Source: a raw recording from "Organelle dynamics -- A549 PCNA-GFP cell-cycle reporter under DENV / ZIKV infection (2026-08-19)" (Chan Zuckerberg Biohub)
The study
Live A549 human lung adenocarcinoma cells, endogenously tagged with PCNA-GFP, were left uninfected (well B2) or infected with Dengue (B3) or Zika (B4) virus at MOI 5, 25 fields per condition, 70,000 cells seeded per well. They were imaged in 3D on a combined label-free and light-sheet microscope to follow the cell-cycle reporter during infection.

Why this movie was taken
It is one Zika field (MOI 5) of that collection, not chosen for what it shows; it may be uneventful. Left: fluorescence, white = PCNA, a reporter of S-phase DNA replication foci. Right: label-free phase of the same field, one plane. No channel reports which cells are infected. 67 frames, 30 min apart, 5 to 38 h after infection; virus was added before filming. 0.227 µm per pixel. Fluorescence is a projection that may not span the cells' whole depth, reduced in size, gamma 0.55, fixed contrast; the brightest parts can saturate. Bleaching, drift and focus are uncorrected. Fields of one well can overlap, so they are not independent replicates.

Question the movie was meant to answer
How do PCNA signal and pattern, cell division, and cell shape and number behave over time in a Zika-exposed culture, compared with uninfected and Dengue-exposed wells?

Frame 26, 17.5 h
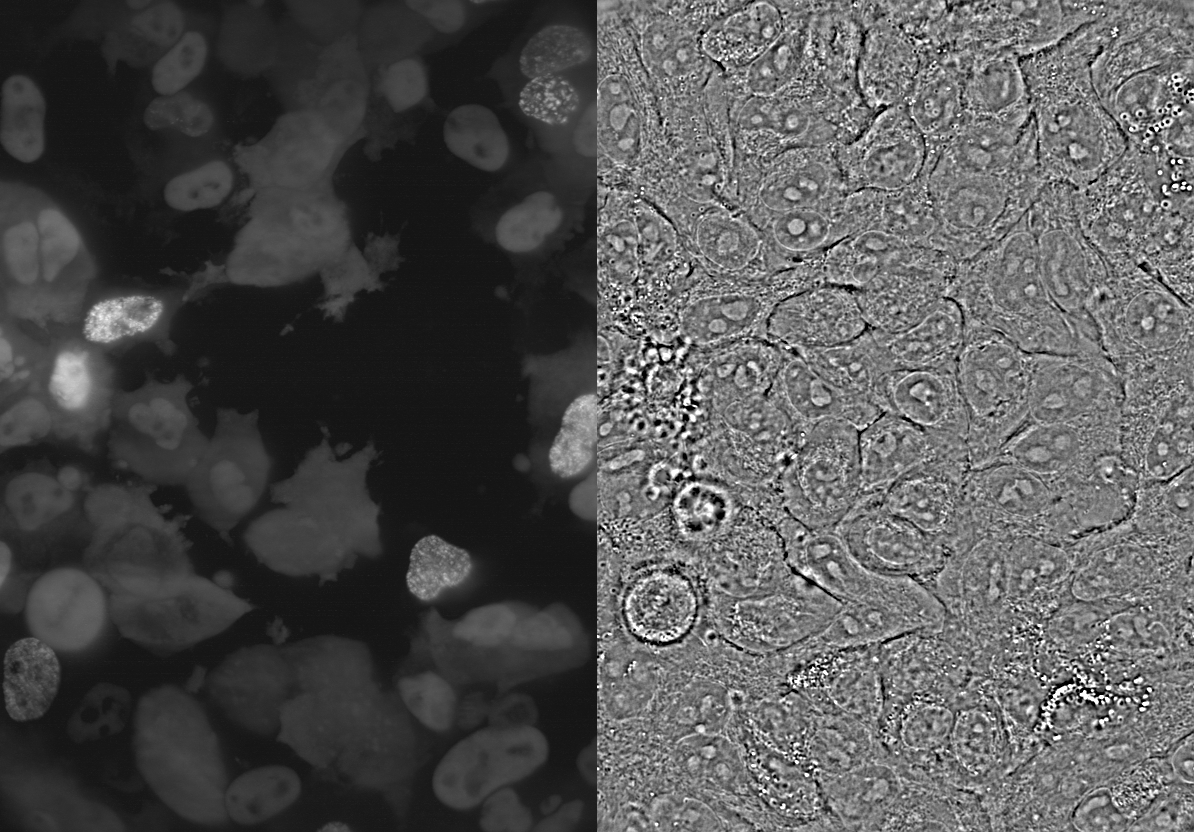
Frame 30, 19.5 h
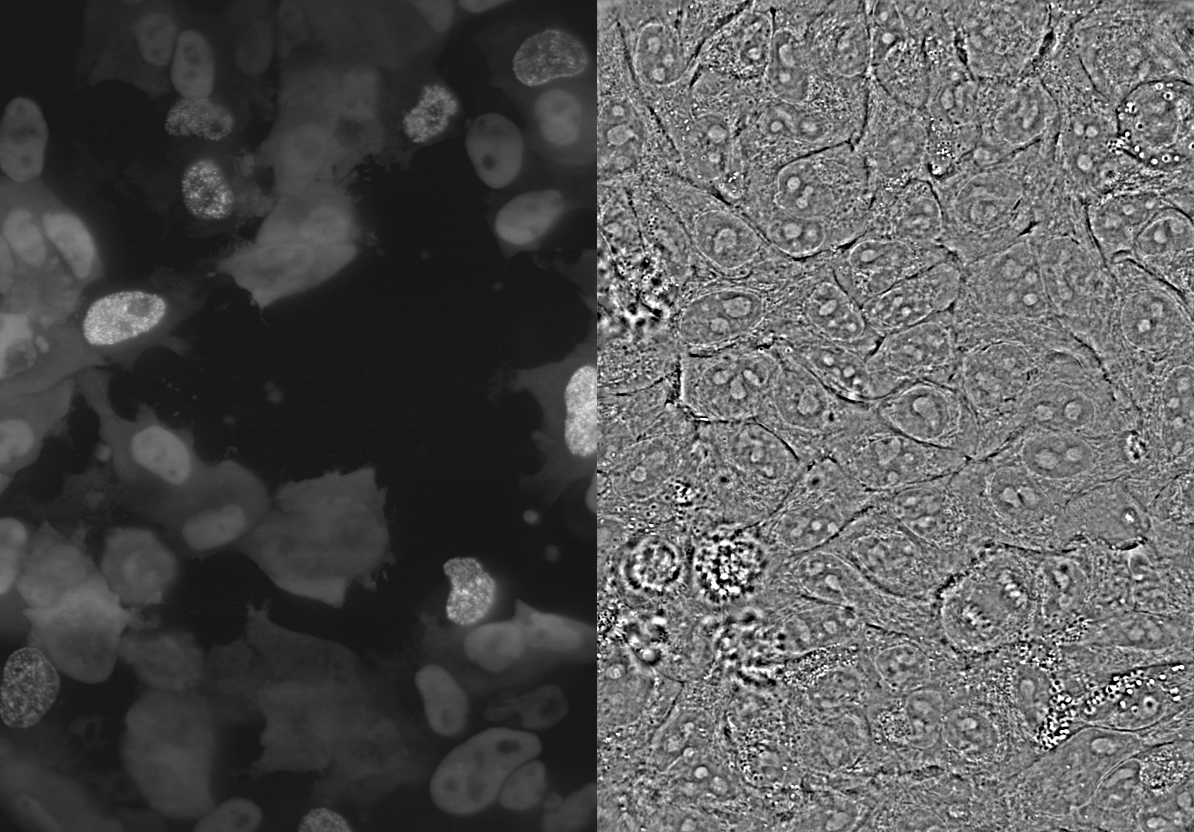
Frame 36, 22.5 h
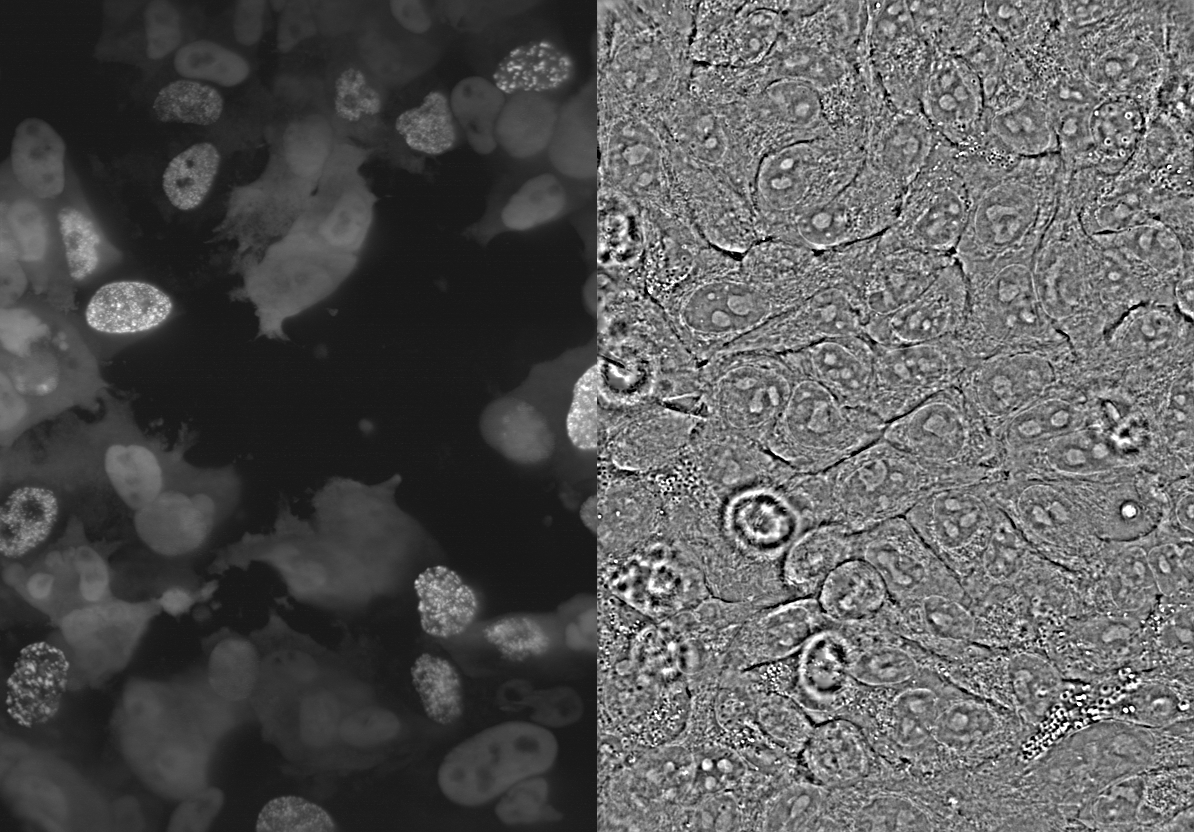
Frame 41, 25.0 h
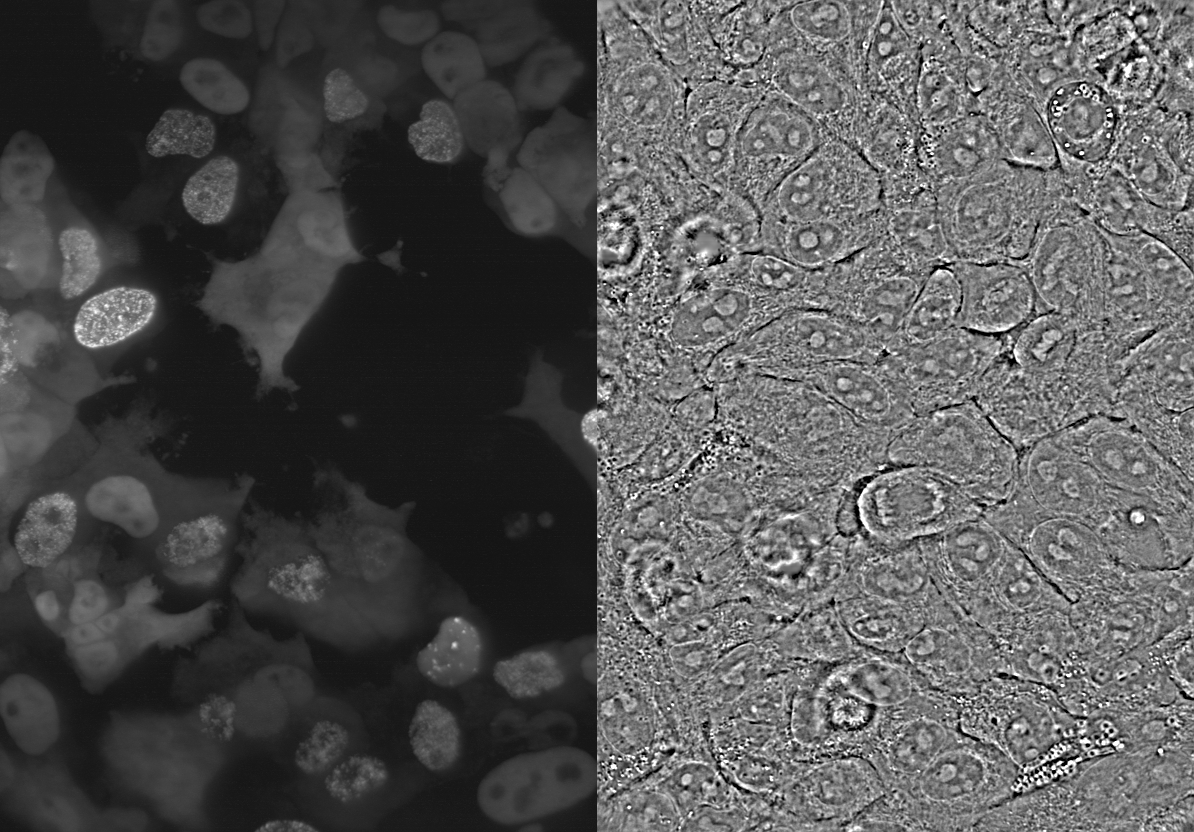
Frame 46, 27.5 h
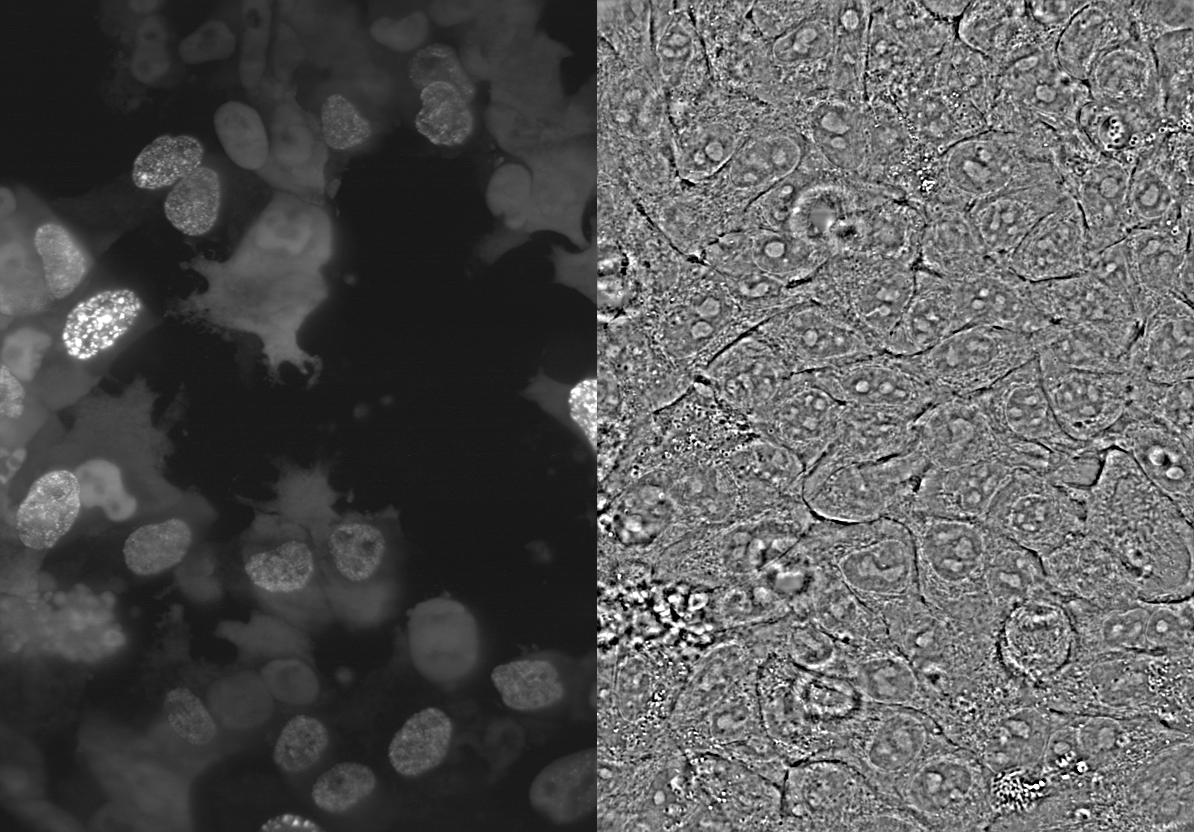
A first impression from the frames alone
Likely sisters diverge: one enters S about 8 h after division, the other stays smooth for at least 21 h, although it regained nuclear PCNA first. Seen: two nuclei re-form in neighbouring bodies by 17.5-19 h. The upper one is the brighter in PCNA from about 19 h, yet shows no foci in any displayed frame up to 38 h. The lower one, with weaker nuclear contrast, fills with foci at 24.5 h. The upper nucleus changes from oval to bean-shaped, bent and finally wedge-shaped beside replicating neighbours. Known: in other epithelial lines, newborn cells can split into proliferating and p21-high quiescent states, often because of damage inherited from the mother. Inferred: unequal inheritance of a stress or infection state could divert one daughter. It also means early PCNA re-import did not predict early replication here. The notes call this nucleus G1 but do not follow it to the end.

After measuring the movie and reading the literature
Sister cells part ways after dividing
In one pair of sister cells in a Zika-exposed dish, one began copying its DNA 8 hours after division while the other had not started after 21.5 hours, and one similarly mismatched pair in an uninfected dish shows that such a gap can arise without the virus.

Not tested first: no marker of infection, p21, CDK2 or DNA damage exists here, and rates of sister mismatch per well were not measured. What follows is one pair in one Zika-well movie and five comparison pairs in four others.

After a cell divides, its daughters need not start replicating DNA together. The first reader saw a striking case and suspected an unequally inherited stress or infection state.

The divergence is seen. One mother rounds at 16.0 h and is two touching cells at 16.5 h in both channels. The lower daughter shows replication foci at 24.5 h, 8 h after division; texture rises from about 0.03 to 0.14. The upper shows none by eye in 42 half-hourly frames from 17.5 to 38 h. Its raised texture values come mainly from discs touching an edge or a replicating neighbour. The lower nucleus is partly hidden by another cell at 21-24 h, and the fluorescence is a projection. Two corrections: the nuclei reappear together and the upper then becomes brighter (45 v 29 at 19.0 h), so 'regained first' is not shown; and the replicating daughter is replaced by fragments at 35.5 h.

The viral reading is weakened by an uninfected pair, 1 of the 5 comparison pairs. In B2_0053 a division at 13.0 h gives one daughter that enters S about 11 h later and another that stays smooth for about 23 h and then enters S. That smooth phase exceeds the 21.5 h watched here, so the film's end does not show arrest. Against this, the gap here (at least 13.5 h) already exceeds the 12.5 h there. Three other pairs (Zika, Dengue, uninfected) were 2-4 h apart and one uninfected pair was together. Pairs were chosen by eye. The later sister was brighter early in 4 of 5 staggered pairs, but the Dengue pair opposes it and several discs are unreliable, so I claim no rule.

The phenomenon is known. In uninfected A549 with tagged PCNA, about 21% of cells become CDK2-low after mitosis, p21-dependently (PMC11876327). In RPE1, sister G1 lengths correlate moderately and 29% of mitoses leave one sister with a damage focus (PMC5364389); sister G1 differences despite equal cyclin D1 inheritance are also reported (PMC5464964). The record says nothing on sisters.

Best reading: ordinary G1-length variation, perhaps a spontaneous pause (inferred). A viral cause is neither needed nor excluded. That the pausing sister outlasted the replicating one is a single event, a lead only.

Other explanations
1. Virus-caused pause of one daughter (unequal infection or stress): about 10%. For: Zika well, MOI 5; gap at least as long as any seen. Against: 1 uninfected pair with a 12.5 h gap and a 23 h smooth phase. Infection status of both cells unknown, so not testable here.
2. Unequal inheritance of maternal replication damage leading to p21: a mechanism within the best explanation, about 30-40%; in RPE1 only one sister has a 53BP1 focus in 29% of mitoses (PMC5364389). Not testable here.
3. Compression of the bent nucleus delays S: 5-10%. For: it bends beside a replicating neighbour. Against: bent nuclei replicate elsewhere (B2_0053 f33-43; B4_0109), and U was smooth while still oval.
4. Tracking swap: about 3% for U; somewhat higher for L, which is hidden at 21-24 h. Against: cytokinesis in both channels and a continuous U track.
5. Foci missed through defocus or incomplete projection: about 2%. Against: 42 half-hourly frames without foci, visible nucleoli, focal neighbours in the same frames.

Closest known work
NEAREST, PMC11876327 (opened): A549 with endogenous mRuby-PCNA and CDK2 sensor; about 21% CDK2-low after mitosis, p21-dependent; p21 loss removes the prolonged G0/G1 state. Same cell type and kind of reporter, uninfected; I saw no sister-pair analysis in the passages read. Left as new: only that one such pair was filmed in a Zika-exposed well.
PMC5364389 (opened): RPE1 with PCNA and p21; sister G1 lengths correlate moderately (R=0.53); 29% of mitoses leave just one sister with a 53BP1 focus; cells with foci have longer G1. Different line, no virus.
PMC5464964 (opened): endogenous PCNA reporter; 68% of sister pairs in one analysis developed distinct cyclin D1 kinetics and differed in G1 length despite equal inheritance.
PMC10359942 (abstract only): daughter proliferation-quiescence choice after glucose withdrawal.
PMC3360651 (abstract only): RSV matrix protein causes G1 arrest in A549; different virus, population level.

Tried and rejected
Early nuclear PCNA brightness as a predictor of late S entry: by centre median the later sister was brighter in main (45 v 29), B2_0053 (20 v 12), B4_0109 (17 v 11) and B2_0106 C (14 v 11), but dimmer in Dengue B3_0141 (27 v 32); the synchronous B2_0106 pair was equal (34 v 34). By nucleus/cytoplasm ratio B2_0106 C reverses (1.3 v 2.6). The B4_0109 lower and B2_0106 right contours merged with cytoplasm or a neighbour, the discs can include nucleoli, and the call's label for pair C lists left/right in the opposite order to its numbers. So a trend of 4 of 5 staggered pairs by brightness, 3 of 5 by ratio, from unreliable discs: not claimed, and not excluded.
A crescent beside L at 21.5-23 h looked like cell-in-cell; phase shows a rounded granular cell there, gone by about 26-27 h, and a projection cannot tell on top from inside.
Raised U texture: see observation details.
Not run: re-segmentation in 3D, the archive's ultrack lineages, sister-lag rates per well; the first two are not available here and the last would need many more pairs.

